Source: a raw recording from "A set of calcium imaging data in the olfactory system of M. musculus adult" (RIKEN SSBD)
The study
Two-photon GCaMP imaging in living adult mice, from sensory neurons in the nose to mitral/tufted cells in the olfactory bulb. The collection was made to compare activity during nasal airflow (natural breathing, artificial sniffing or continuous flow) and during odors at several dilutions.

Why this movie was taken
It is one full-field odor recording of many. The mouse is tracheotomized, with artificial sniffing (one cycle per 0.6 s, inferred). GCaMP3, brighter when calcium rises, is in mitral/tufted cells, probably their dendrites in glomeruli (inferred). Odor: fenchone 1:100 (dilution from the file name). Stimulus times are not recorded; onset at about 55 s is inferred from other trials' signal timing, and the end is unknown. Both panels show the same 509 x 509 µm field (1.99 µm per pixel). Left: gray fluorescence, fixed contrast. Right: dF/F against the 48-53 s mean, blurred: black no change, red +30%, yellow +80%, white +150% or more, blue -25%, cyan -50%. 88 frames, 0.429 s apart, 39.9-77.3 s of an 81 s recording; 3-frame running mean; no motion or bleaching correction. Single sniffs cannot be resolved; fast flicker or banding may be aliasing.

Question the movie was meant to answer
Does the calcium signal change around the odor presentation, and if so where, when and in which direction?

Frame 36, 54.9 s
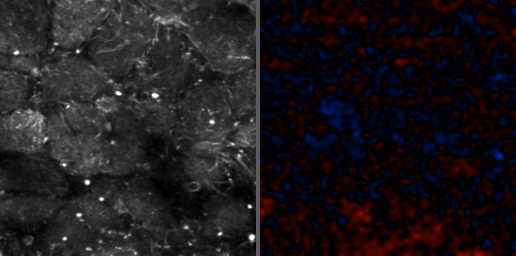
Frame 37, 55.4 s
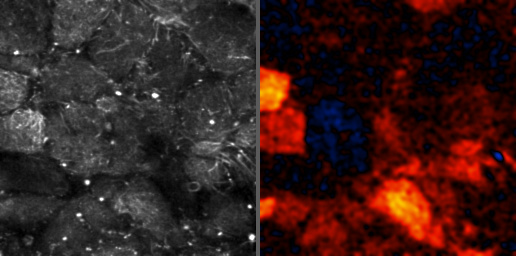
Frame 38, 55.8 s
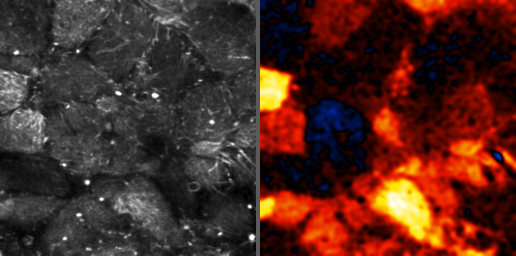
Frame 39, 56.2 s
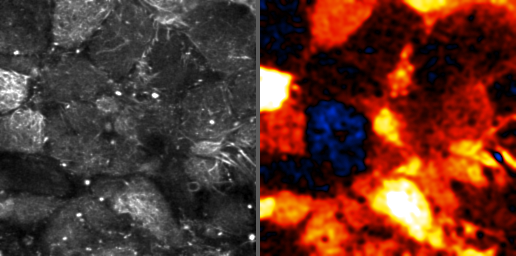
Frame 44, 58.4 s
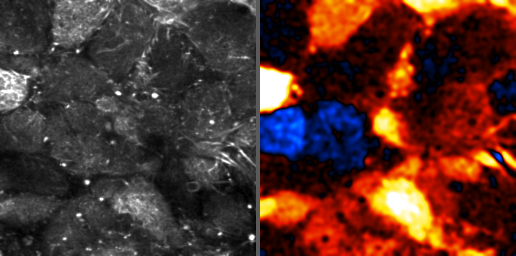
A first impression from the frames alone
A roughly one-sniff burst flips to lasting suppression. Seen: calcium is up 20-30% at 55.4-56.2 s, at reference by 56.7 s and clearly below it by 58.0-58.4 s, then stays low for more than 15 s. Its upper neighbour stays saturated over this time. Per the notes, two repeats show the same reversal. Known: local interneurons or reduced receptor input can suppress mitral/tufted cells. Inference: inhibition or receptor antagonism may overtake a short excitatory drive, so the sign of the response depends on when it is read. A mean over the odor period would score this unit as purely inhibited.

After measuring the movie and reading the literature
One bright burst, then lasting low activity
When the odor fenchone arrives, one glomerulus (a relay unit in the mouse smell center) brightens for about a second or two. In all three repeats it then falls below its starting level, loses its detectable sniff rhythm and stays low for about 6-8 seconds after odor responses elsewhere stop.

Glomeruli hold the dendrites of mitral and tufted cells, the bulb's output neurons. The tests that would give a cause (input imaging, dilution series, inhibitor block, air-only switch) cannot be run on these files. What follows is a confirmed event with an untested cause, in one glomerulus of one mouse.

The reader's observation holds in 3 of 3 trials. In the main movie the unit rises 31-38% at 55.4-56.2 s, is at baseline at 56.7 s, below it by 57.1 s and then about 34% below. The repeats show bursts of 85% and 46%. It fills the unit and is not spill from the bright neighbour. In two trials it is the only region that does this; in Fen_1 three tiny patches join it.

The movie is a three-frame running mean. Undoing that places the rise in one scan, with decay over one to three scans. Averaging therefore broadens and lowers the burst but cannot create the reversal. 'Roughly one sniff' is possible, not shown. The reader's claim about the mean over the odor holds in two trials (-25%, -18%) and barely in the third (-4%). Percent suppression partly reflects how active the unit was before.

During suppression the unit loses its 0.66 Hz ripple, the expected alias of the 0.6 s sniff. In a blind tiling, 6 of 27 rippling tiles lost it, all in this unit; the adjacent, purely suppressed unit kept about half to three quarters. Other responses drop at 67.8-68.2 s, yet this unit regains a quarter of its loss only at 74.3-76.0 s.

One measurement went against my first reading. I had taken the trial-constant floor as a sign of silence, but the neighbour that keeps its ripple has an equally constant floor. GCaMP3 may also hide a small remaining ripple.

Two causes tie at about 45%. Input may fail after a strong drive: firing data predict this for the most sensitive glomeruli (PMC8369031), and glutamate imaging shows biphasic, adapting input (PMC8059884). Or inhibition within the bulb may take over (PMC12236928); strong neighbours stay raised after odor, so it could also last. Receptor antagonism alone does not explain the burst. The reader's inference that inhibition overtakes excitation is thus possible but not established.

The nearest paper, PMC8059884, already reports this type of response. What remains is a clear example with lost sniff ripple and late recovery. The source paper was not found, and its Fig. S4 may show it.

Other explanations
1. INHIBITION INSIDE THE BULB, lateral or intraglomerular, overtaking a short excitation: about 45%, a tie with the leading account. For: strong responders adjoin it; PMC12236928 reports a short excitable window then prolonged odor-evoked inhibition; PMC8578712 reports suppression persisting under GABA-B block; the upper and lower strong responders stay raised by about 0.5-1.1 after 68 s, so inhibitory drive could persist. Against, weakly: the adjacent suppressed unit keeps its ripple and recovers sooner. Strong inhibition could also abolish ripple, so this does not separate the two.
2. RECEPTOR ANTAGONISM OR INVERSE AGONISM: about 5%. Could remove tonic input; does not by itself explain the burst.
3. VALVE OR AIRFLOW PULSE makes the burst, odor only the suppression: about 4%. Air-only test missing. No burst at odor offset in this unit, but it is then suppressed, so that is a weak test.
4. ARTEFACT: about 1%. The running mean widens and lowers the burst but cannot reverse its sign; black level changes the percentages, not the signs (peak +37 to +64%, floor -34 to -57% for offsets 0-0.1). Single optical plane, so out-of-focus light may dilute all values.

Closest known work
NEAREST: PMC8059884 (opened). Same: excitation then suppression across inhalations (biphasic, 3.5% of responding glutamate pairs), stronger adaptation and loss of inhalation coupling at high concentration. Differs: no fenchone at 1:100 in the passages read, and no unit shown there, in what I read, losing ongoing ripple and staying low for 6-8 s after odor. What is left as new is only this example.
PMC8369031 (passages): review noting the predicted transient-then-silent response of the most sensitive glomeruli; a prediction, not this recording.
PMC12236928 (passages): short mitral/tufted excitability then inhibition, over tens to hundreds of ms.
PMC8578712 (passages): suppression persists under GABA-B block; less adaptation when postsynaptic glutamate receptors are blocked.
PMC6597857 (passages): detecting suppression depends on baseline activity, as here.
PMC11908152 (passages): responses that fall at higher concentration, explained by inhibition.
PMC7335155 (passages): receptor antagonism in mixtures; basis for a rival only.
PMC3610170 (passages): adapting responses; no such reversal in the passages read.
PMC13116878 (not opened; abstract): basal glomerular activity is partly airflow-driven.

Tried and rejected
Drift, saturation, duplicated frames: do not explain it. Spill from the upper neighbour: flat profile, and the sign changes while that neighbour stays bright. Mixed unit: halves agree. Smoothing as sole cause: undoing it makes the burst taller and shorter. Weaker sniffing during odor: the upper neighbour's ripple grows. My own first reading that a trial-constant floor shows silence: withdrawn, because the neighbour that keeps its ripple has an equally constant floor. Source paper and a printed fenchone case: not found.

